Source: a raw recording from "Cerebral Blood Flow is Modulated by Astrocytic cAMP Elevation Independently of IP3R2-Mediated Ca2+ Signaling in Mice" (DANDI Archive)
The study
The authors ask whether a rise in cAMP in astrocytes, the cells that wrap the brain's blood vessels, changes vessel diameter, and whether that needs calcium release through IP3 receptor type 2. bPAC, a bacterial enzyme that makes cAMP under blue light, is expressed in mouse cortical astrocytes by AAV. Other recordings include IP3R2 knockouts, controls, startle and whisker stimulation.

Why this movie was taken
It is one of several one-photon recordings with different pulse lengths (200 ms, 1 s, 3 s), not chosen for what it shows. Male C57BL/6j mouse, 10 weeks, ketamine-xylazine anaesthesia, bPAC in astrocytes; somatosensory cortex from above. Left: fluorescence of a red astrocytic calcium indicator (brighter when calcium rises); vessels are dark, single cells are not resolved. Right: smoothed brightness change from the first 14 s (mid-grey none, white brighter, black dimmer; range ±65%). Blue light at 14.2 to 14.4 s; an even flash then is light leaking into the camera. Clip 0 to 89.4 s, 150 frames, 0.6 s apart, each averaging 3 raw frames (5 Hz); an excerpt of a longer recording. Scale not recorded. Motion and bleaching are uncorrected; blood volume, movement and bleaching also change brightness.

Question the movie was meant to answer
Does astrocyte calcium signal, or the look of the vessels, change after a brief blue-light pulse, and if so when and where?

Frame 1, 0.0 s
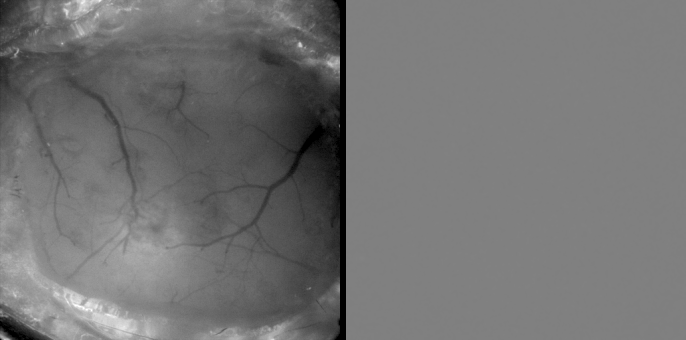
The system is the gliovascular unit of the mouse somatosensory cortex, where astrocytes tile the tissue and press their endfeet against arterioles, capillaries and veins. In other work, G-protein-coupled signals acting through IP3 make IP3R2 release calcium from the astrocyte's endoplasmic reticulum, while cAMP runs as a separate messenger through effectors such as PKA. Whether cAMP also draws on that calcium store, and whether it changes vessel tone, is what the experiment probes: the bPAC in these astrocytes will make cAMP during a 200 ms blue pulse.

For now the light is off and the anaesthetised cortex is at baseline. The astrocytes give a diffuse, pooled glow, with surface vessels silhouetted against it because blood carries no indicator and haemoglobin absorbs light. Thick trunks taper into fine branches; the darkest are probably veins and some fainter, thinner ones arterioles, but the frame cannot prove it. Tissue around the lower branches of the central vessel is brighter, which could reflect more indicator, uneven illumination or less overlying blood, so it need not mean higher resting calcium. The change map is uniform, so astrocyte calcium and blood content match their pre-pulse average here.

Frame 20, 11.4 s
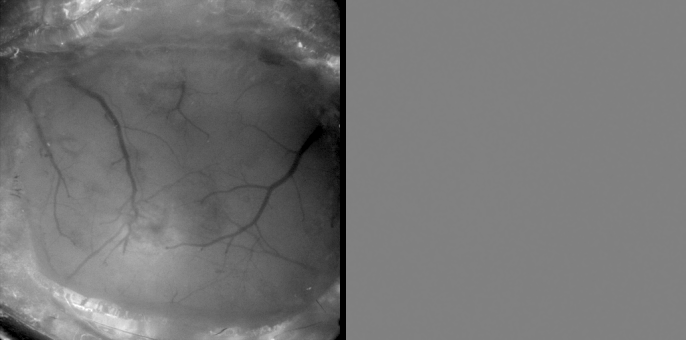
The astrocytes stay at rest through these 11 s: their pooled calcium signal neither rises nor falls visibly anywhere in the window, and the surface vessels keep their course, calibre and darkness. Because the map compares each moment with the average of this same pre-pulse period, it says only that the cortex is steady, not how high resting calcium is.

That steadiness is useful. No spontaneous calcium surge is large or synchronous enough to show, as expected under ketamine-xylazine, which in other work suppresses the noradrenaline-driven astrocyte calcium waves of awake mice. Small events in single astrocytes or endfeet could still be happening, averaged away by the pooled glow and the wide display range. Bleaching, movement and slow swings in blood volume are also too small to see here, so a change of tens of percent after the pulse would be hard to blame on drift.

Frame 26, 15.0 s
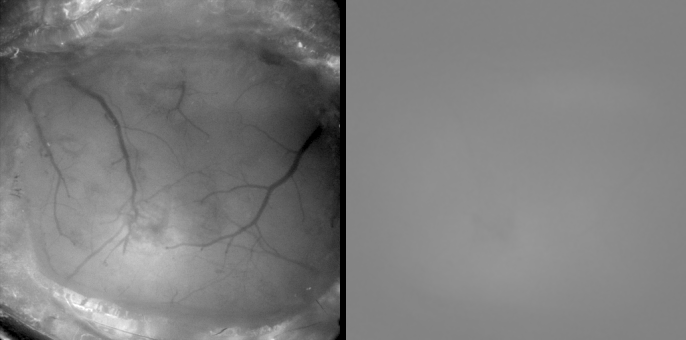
The astrocytes appear to begin a calcium rise within about a second of the blue pulse. While the light is on, the window brightens evenly by about 5%, which is leaked light. By 15.0 s, with the light off, the edges are back near baseline but a broad rise of roughly 5-9% remains, reaching 10-11% in the tissue below the central vessel's terminal branches, with a fainter patch toward the upper right. A small area beside those branches rises a little less than the tissue around it, perhaps because it has fewer responsive astrocytes or more overlying blood.

In other work bPAC raises cAMP quickly, with a cAMP-gated current peaking little more than a second after a 50 ms flash [PMC8522238]. If bPAC is the trigger here, an onset this fast suggests that cAMP is coupled quickly to calcium; elsewhere PKA sensitises IP3 receptors, including IP3R2, to IP3 [PMC5471599], but this movie cannot identify the route. Some red indicators also brighten directly under blue light, so whether the signal keeps growing in the dark will matter. Surface vessels show no clear calibre change, so any vascular response is not yet visible.

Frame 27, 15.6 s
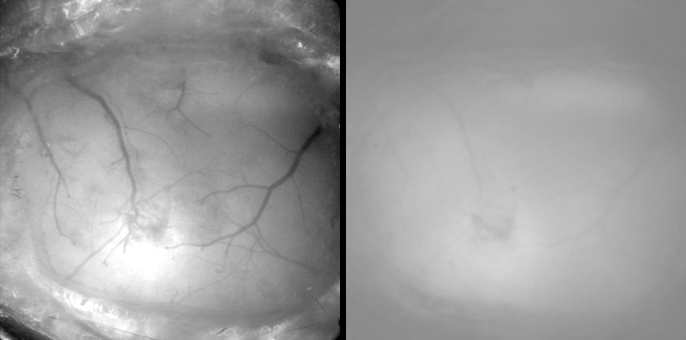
The astrocytes' calcium rise accelerates in the dark: more than a second after the pulse ended, the pooled indicator signal has climbed from under 10% to roughly 30% above baseline over much of the exposed cortex. Leaked light stops with the lamp, and direct photoactivation of a red indicator decays with a half-life of under a second in other work [PMC3586699], so growth at this stage favours a real calcium response. It rises across the window nearly together, without a visible travelling front, as expected if bPAC is activated in many astrocytes at once. Accumulated cAMP is probably triggering calcium release or entry, but the source cannot be told here.

The response is strongest below the central vessel's terminal branches, at about 40%, and weaker toward the upper middle, perhaps reflecting uneven expression or light delivery. The trunks stand out in the change map because blood carries no indicator, and the patch beside the branches rises less than its surroundings. Vessel calibre looks unchanged, so calcium is leading any visible vascular response, and reduced blood volume is an unlikely cause of so large and fast a rise.

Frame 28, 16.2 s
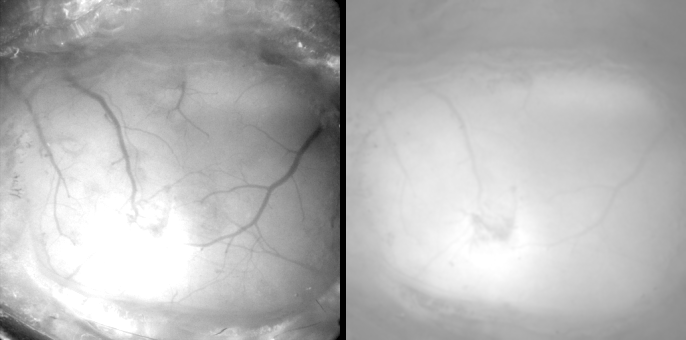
The astrocytes' calcium is still climbing fast, but no longer accelerating: in 0.6 s the pooled signal has gained about 17 points, against about 22 in the step before, and now averages roughly 45% above baseline across the exposed cortex. It ranges from about 30% toward the right vessel to the map's limit below the central vessel's terminal branches. A rise this large about two seconds into the dark further weakens leaked light as an explanation. The shape, a steep start that then eases, is what one would expect if release that feeds on itself, as through IP3 receptors in other work, begins to be opposed by clearance, but recruitment of more astrocytes followed by exhaustion of the recruitable ones would look the same in a pooled signal.

The spatial pattern holds. Tissue across the window climbs together, with the upper middle still weaker and the patch beside the terminal branches lower but also rising, so local gain probably differs more than timing, and no front crosses the cortex. The larger trunks keep their calibre. The fine lower branches are lost in display glare from the bright tissue, so their disappearance says nothing about constriction.

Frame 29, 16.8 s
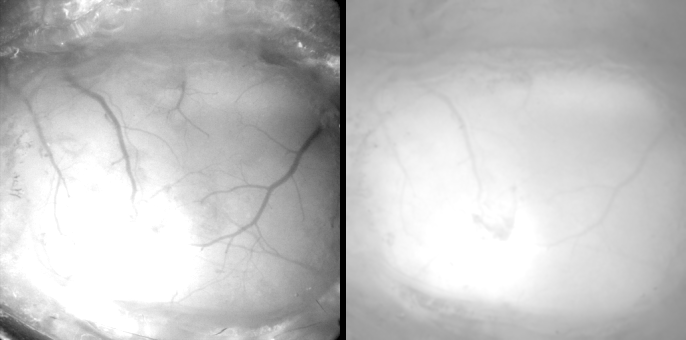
The astrocytes' calcium is still rising, but the climb has slowed sharply across the whole cortex: about 7 points in this step against about 17 in the last. This suggests that release is now nearly matched by reuptake and extrusion, or that the responsive astrocytes are mostly already recruited. Around the central vessel's lower end and toward the left vessel, the signal now reaches the map's +65% limit, so its true size and slope there are hidden.

The saturated area has grown outward, mainly leftward, but this is not good evidence of a travelling wave: tissue that was rising everywhere is simply crossing the display ceiling at different times. The patch beside the terminal branches has shrunk as its margins brighten, and at about 60% it is itself a strong responder, only slightly weaker than the tissue around it.

The trunks away from the glare keep their calibre. The central vessel's tip seems to thin and vanish only where surrounding tissue saturates, so constriction cannot be inferred.

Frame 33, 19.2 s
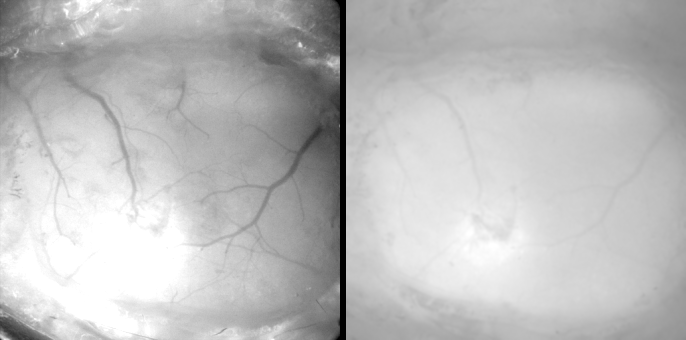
The astrocytes' calcium response has passed its peak: the pooled signal still grew until about 17.4 s, roughly 3 s after the pulse, then fell. By 19.2 s most of the window is back below the map's ceiling, at roughly 40-50% above baseline. Only tissue just below the central vessel's terminal branches stays near the limit. The saturated area shrinks toward this site because its response was strongest, so this is not evidence of a retreating wave.

In other work, bPAC stays active for many seconds after light, so cAMP probably remains raised while calcium falls. Calcium would then not simply track cAMP: reuptake into the endoplasmic reticulum, extrusion, store depletion or channel inactivation could each end the rise. Greater blood volume could also dim the signal, but a contribution cannot be separated here.

The central vessel's tip and lower branches reappear along their former courses as the glare clears, confirming that their disappearance was not constriction. The trunks show no obvious calibre change.

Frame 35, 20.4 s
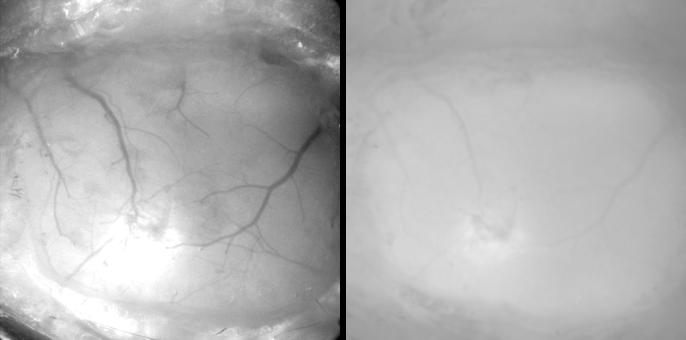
The astrocytes continue to clear calcium, and the decline is smooth and shared across the cortex. Over 1.2 s the pooled signal drops from roughly 40-50% to 35-40% above baseline in most of the window. The strongest site, below the central vessel's terminal branches, has come off the map's ceiling to about 50%, so its fall can now be followed too. It remains the highest point, and no front sweeps inward or outward, so local gain still seems to differ more than timing.

The fall is slower than the steepest part of the rise, as expected if a fast release is followed by steadier pumping back into the endoplasmic reticulum and out of the cell. Indicator unbinding could also slow it.

The branch running down and left from the terminal branches is clear again as the glare recedes. The large trunks neither widen nor narrow visibly, so surface vessels offer no evidence that dilation is causing the dimming, although unresolved smaller vessels could contribute.

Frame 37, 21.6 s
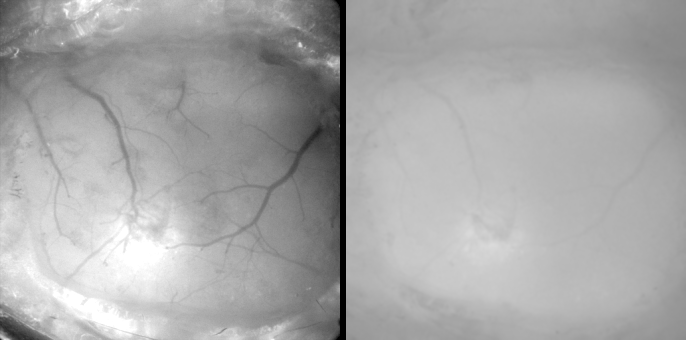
The astrocytes keep lowering their calcium at a similar proportional pace, with no second surge: over 1.2 s the pooled signal falls from roughly 35-40% to about 30% above baseline across most of the window. The fall is again shared, which fits many astrocytes pumping calcium back into stores and out across the membrane in parallel. If cAMP is still raised, as bPAC's slow shut-off in other work suggests, it is not sustaining calcium at its peak.

Tissue below the central vessel's terminal branches remains highest, falling from about 50% to a little over 40%, while the small patch beside them stays lower than its immediate surroundings. The core of that site is still fully white in the fluorescence view, but only because that view has a display ceiling: the change map there keeps falling smoothly, so the astrocytes at the site are recovering along with the rest.

Two short branches descending into this site become clearer as the surrounding glare shrinks, so they are being unmasked rather than dilating. The trunks keep their visible calibre.

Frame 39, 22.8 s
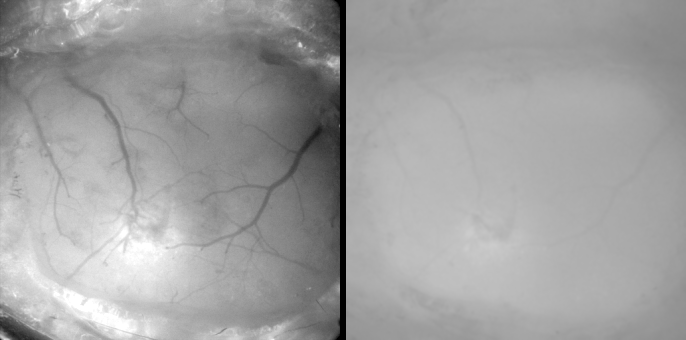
The astrocytes bring calcium down further, with no plateau and no rebound: over 1.2 s the pooled signal falls from roughly 30% to about 26% above baseline across the window. Calcium has therefore lost more than half of its peak rise in about five seconds, while the tissue still dims together. This fits uptake and extrusion outpacing any remaining release in many astrocytes in parallel; if cAMP is still raised, it is not holding calcium up.

Below the central vessel's terminal branches, the fully white core of the fluorescence view breaks into a smaller, textured patch as the site comes down to about 35%. It remains the highest point, so its astrocytes are following the same course from a higher peak.

The trunks fade in the change map as the surrounding tissue returns toward baseline, because blood never shared the calcium rise. A clearly dilating trunk should instead gain dark margins, and none appear, so no calibre change is resolved here.

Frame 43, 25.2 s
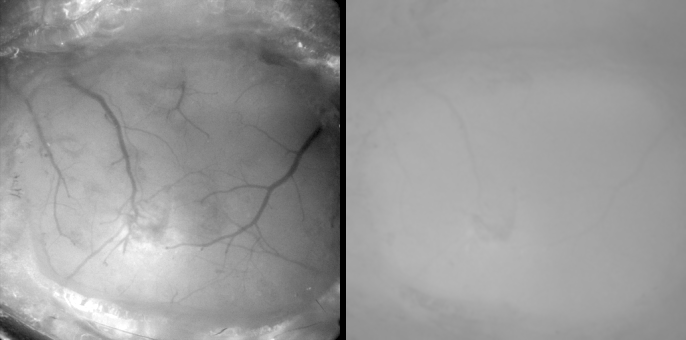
The astrocytes are still clearing calcium, but more slowly: over 2.4 s the pooled signal falls from roughly 26% to just over 20% above baseline across the window, where the same interval earlier cost about twice as much. Pumps and exchangers slow as calcium nears rest, so this easing is expected, though residual release driven by lingering cAMP could also hold up the tail.

Below the central vessel's terminal branches, the strongest site drops faster, so that by 25.2 s it stands at just under 30%, only about a tenth above the tissue to its left. It stays bright in the fluorescence view mainly because its baseline was bright. This qualifies my earlier view that only local gain differs: with gain alone the site would stay proportionally higher, so it probably also recovers faster, or local blood volume is adding to its dimming. The patch beside it stays a few points below its immediate surroundings, yet at about 23% it is no lower than the window as a whole.

The trunks and exposed branches keep their calibre within what this view resolves, so no vascular response is evident about 11 s after the pulse.

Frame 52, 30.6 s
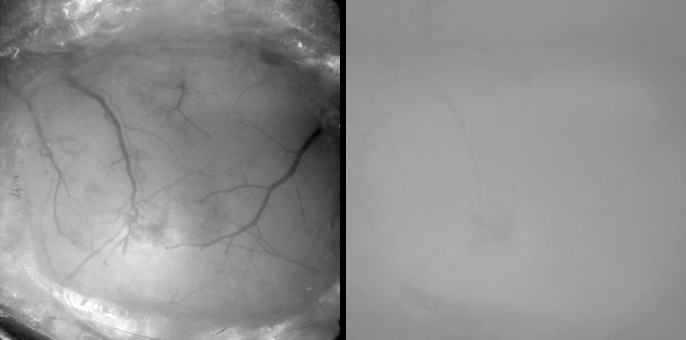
The astrocytes are now in a slow tail of calcium recovery: over 5.4 s the pooled signal eases from just over 20% to about 17% above baseline across the window, far slower than the decline just after the peak, with no second surge. Pumps and exchangers clear less as calcium nears rest, so some tail is expected, but weak release driven by lingering cAMP would look the same.

The strongest site below the central vessel's terminal branches no longer stands out in the change map, at about the same 21% as the tissue to its left, which supports a faster local recovery or local dimming by blood. The patch beside those branches is a few points lower than its surroundings, at about 17%, and is coming down in step with them. Because it was lower from the start, slightly lower responsiveness or overlying blood explains it more simply than a new vascular event, though added blood volume there cannot be excluded.

The trunks and fine branches keep their course and calibre, so about 16 s after the pulse no surface-vessel response is resolved.

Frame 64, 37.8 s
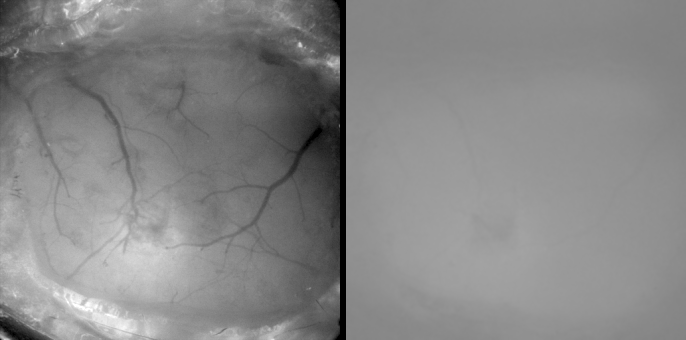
The astrocytes are still well above resting calcium: over 7.2 s the pooled signal drifts from about 17% to about 13% above baseline across the window, with no second surge. The drift is shallow, about half a percent per second, until roughly 36 s, and then the fall quickens to about one percent per second. Slow clearance near rest or weak release under lingering cAMP could explain the shelf, but clearance alone should keep slowing. The quickening suggests that residual release is ending, or that a slow gain in blood volume is beginning to add dimming.

The patch beside the central vessel's terminal branches has fallen with its surroundings, from about 17% to 13%, and stays a few points below them, while the trunks fade from the change map as the tissue dims. That parallel course fits slightly lower responsiveness and gives no sign of a separate local blood response.

The trunks and fine branches hold their calibre about 23 s after the pulse, so no surface-vessel dilation or constriction is resolved.

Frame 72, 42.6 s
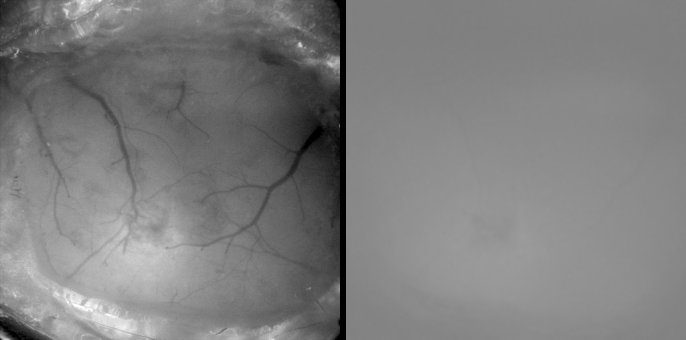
The astrocytes' pooled calcium signal keeps falling at the quicker pace, about 0.9% per second against about 0.5% in the shelf before 36 s. Over 4.8 s it drops from about 13% to 8% above baseline on average. About 9-13% remains below the central vessel's terminal branches and toward the right vessel, and only 3-5% in the upper cortex, always a weaker responder. There is no second surge about 28 s after the pulse. A fall that speeds up as it nears rest is not what simple pumping predicts, so either a residual release has ended or a gradual gain in blood volume is dimming the cortex as well.

The patch beside the terminal branches is losing contrast as its surroundings dim, as an area of slightly weaker response should, so local blood volume need not be invoked for it.

The central and left trunks, their side branches and the fine terminal branches keep their calibre, so no surface-vessel response is resolved; changes in capillaries or deeper arterioles would escape this view.

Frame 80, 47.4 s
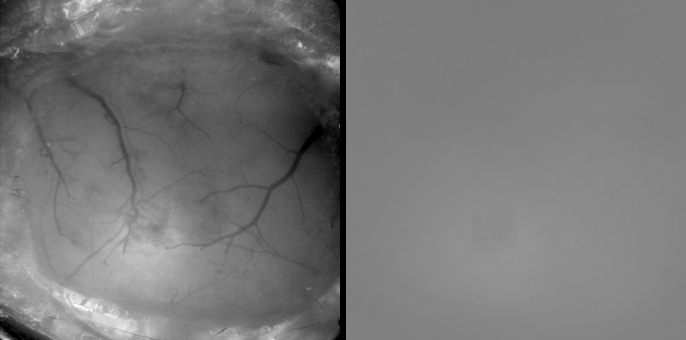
The astrocytes are recovering unevenly. Over 4.8 s the pooled calcium signal falls from about 8% to 4% above baseline on average, still at close to 0.9% per second. The upper cortex and the tissue around the upper left and central trunks are now within a percent or two of their pre-pulse level, whereas roughly 5-10% remains below the central vessel's terminal branches and toward the right vessel. About 33 s after the pulse there is still no second surge, so any cAMP that lingers is not restarting a large, synchronous release.

The remainder no longer simply follows the size of the response: tissue beside the left vessel, which rose to about 60%, is already lower than tissue toward the right vessel, which rose less. Timing now differs across the cortex, unlike during the rise. Calcium may be cleared later there, or a slow gain in blood volume may be reaching different regions at different times.

The patch beside the terminal branches remains faintly low, with no new dimming. The central trunk has faded from the change map as its surroundings reach baseline, and the surface vessels keep their calibre.

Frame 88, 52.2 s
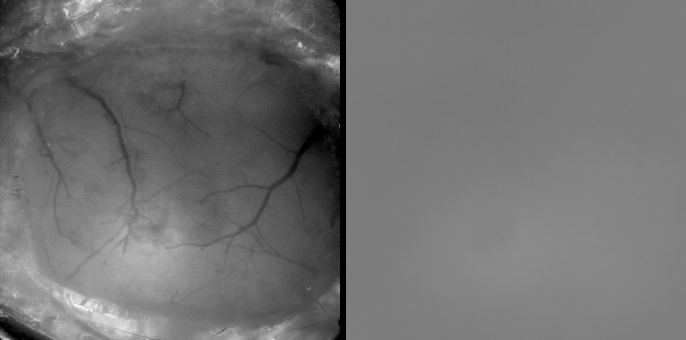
The astrocytes' pooled signal has fallen almost to its pre-pulse average: over 4.8 s it drops from about 4% to 1% above baseline. About 2-5% is left below the central vessel's terminal branches and toward the right vessel. About 38 s after the pulse there is no second surge, so the response remains a single transient.

The upper cortex and the tissue around the left trunk have passed through their pre-pulse level and now sit roughly 2-4% below it. The fall has not eased on reaching baseline, as a purely passive return to rest should. Calcium could be undershooting rest, for example as stores refill, or a slow gain in blood volume could be dimming the tissue. Steady bleaching is a poor explanation, because the signal showed no downward drift in the 14 s before the pulse. The fluorescence says little about whether cAMP is still raised.

The patch beside the terminal branches stays faintly lower than its surroundings without deepening, which gives no new support for local blood accumulation. The trunks and fine branches keep their calibre, so no surface-vessel response is resolved.

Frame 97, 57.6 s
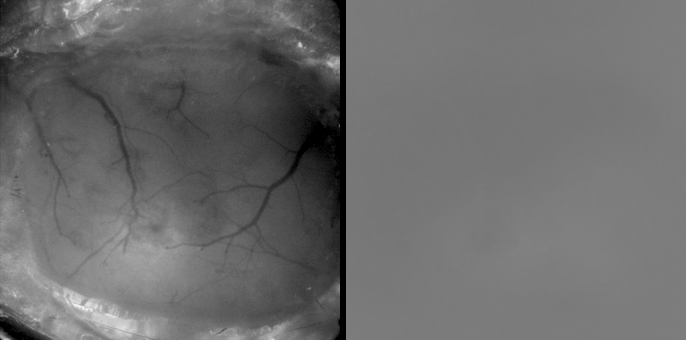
The astrocytes' calcium transient has ended as a visible rise. About 43 s after the pulse, the cortex averages about 3% below its pre-pulse level, and only tissue below the central vessel's terminal branches and toward the right vessel, last to recover, is still at about baseline. If bPAC's cAMP still lingers, it no longer supports a pooled calcium rise large enough to see.

The signal crossed baseline in order, first in the upper cortex and around the left trunk at about 47-49 s, and last toward the right vessel some ten seconds later, so the recovery was staggered although the rise was nearly simultaneous. The upper cortex is now about 5% down. This could be a calcium undershoot, for example if stores are refilling, or a diffuse gain in blood volume; bleaching at a steady rate would not arrive in such an order. The dip's breadth, without vessel-shaped margins, gives no reason to tie it to one surface vessel.

The patch beside the terminal branches is almost level with its surroundings, as expected of an area whose response was only slightly weaker. The trunks and fine branches keep their calibre.

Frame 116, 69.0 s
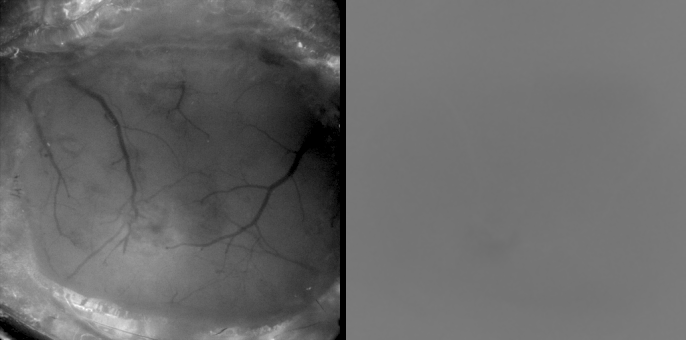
The astrocytes show no second calcium surge as the cortex settles about 6% below its pre-pulse brightness. Over 11.4 s the last tissue to recover, toward the right vessel, also drops below baseline, and the decline slows almost to a stop. This could be a modest calcium undershoot after the transient, or a diffuse gain in blood volume; steady bleaching should not level off.

A small darker arc gradually appears just below the patch beside the central vessel's terminal branches. It lies on the tissue whose calcium rose most, now about 8-9% down, while the patch's core, at about 6.6%, is close to the rest of the cortex. The arc could be a stronger undershoot in those responsive astrocytes, or a small local gain in blood volume.

The central trunk appears as a faintly lighter line in the change map, probably because blood lacks the indicator and dims less than the tissue around it. Narrowing would do the same, but its visible calibre does not change, about 55 s after the pulse.

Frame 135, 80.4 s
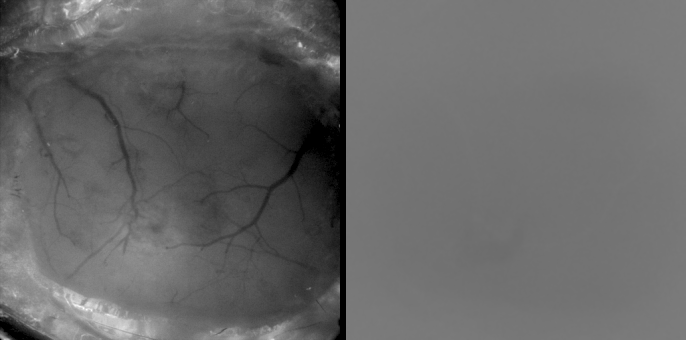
The astrocytes remain at rest, with no second calcium surge about 66 s after the pulse. Over these 11.4 s the window stays 6-7% below its pre-pulse brightness, with the lower cortex dimming slightly further. A shallow dip that persists this long and stays level could be a calcium undershoot or a diffuse gain in blood volume; steady bleaching would have kept deepening it.

Below the patch beside the central vessel's terminal branches, the darker arc is now a clear, faint crescent, about 9% down against about 7% in the tissue around it and 7-8% in the patch's core. It follows the tissue that responded most strongly, and over the window as a whole the dip tends to be deepest where the rise was largest. That favours a change in the responsive astrocytes, such as a larger calcium undershoot, over blood pooling in the patch, but extra blood in the same tissue is not excluded.

The lighter line along the central trunk persists, as expected if the tissue is dimmer and the blood carries no indicator. The surface vessels still show no resolved calibre change.

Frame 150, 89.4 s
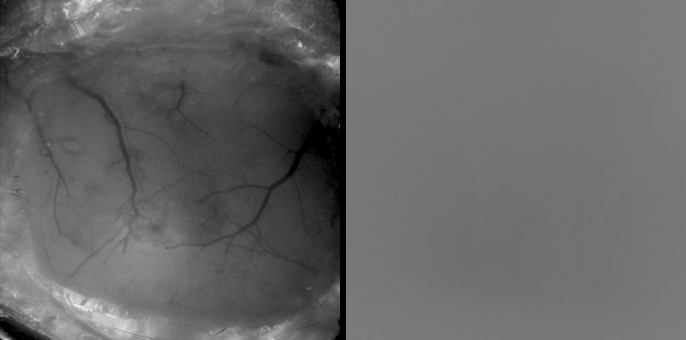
The astrocytes stay at rest to the end of the clip, 75 s after the pulse, with no second calcium surge. The window remains about 6-7% below its pre-pulse brightness and has been level since about 70 s. Such a stable offset could be a calcium undershoot or a little extra blood; a lasting change in the indicator after the transient is also possible, but steady bleaching is not. The crescent below the patch beside the central vessel's terminal branches stays faint and does not grow, so it gives no evidence of a developing local vascular response.

Taken together, one brief pulse was followed by a single calcium transient: a rise within about a second, a peak near 3 s, half recovery within about five seconds, a shelf to about 36 s on the clip, and then a quicker, regionally staggered fall through baseline. If cAMP outlasted it, calcium did not follow. The main surface trunks kept their apparent width to within about 1%, but smaller changes, capillaries and deeper arterioles would escape this view. Without a control or IP3R2 knockout here, neither bPAC dependence nor the calcium source is established.

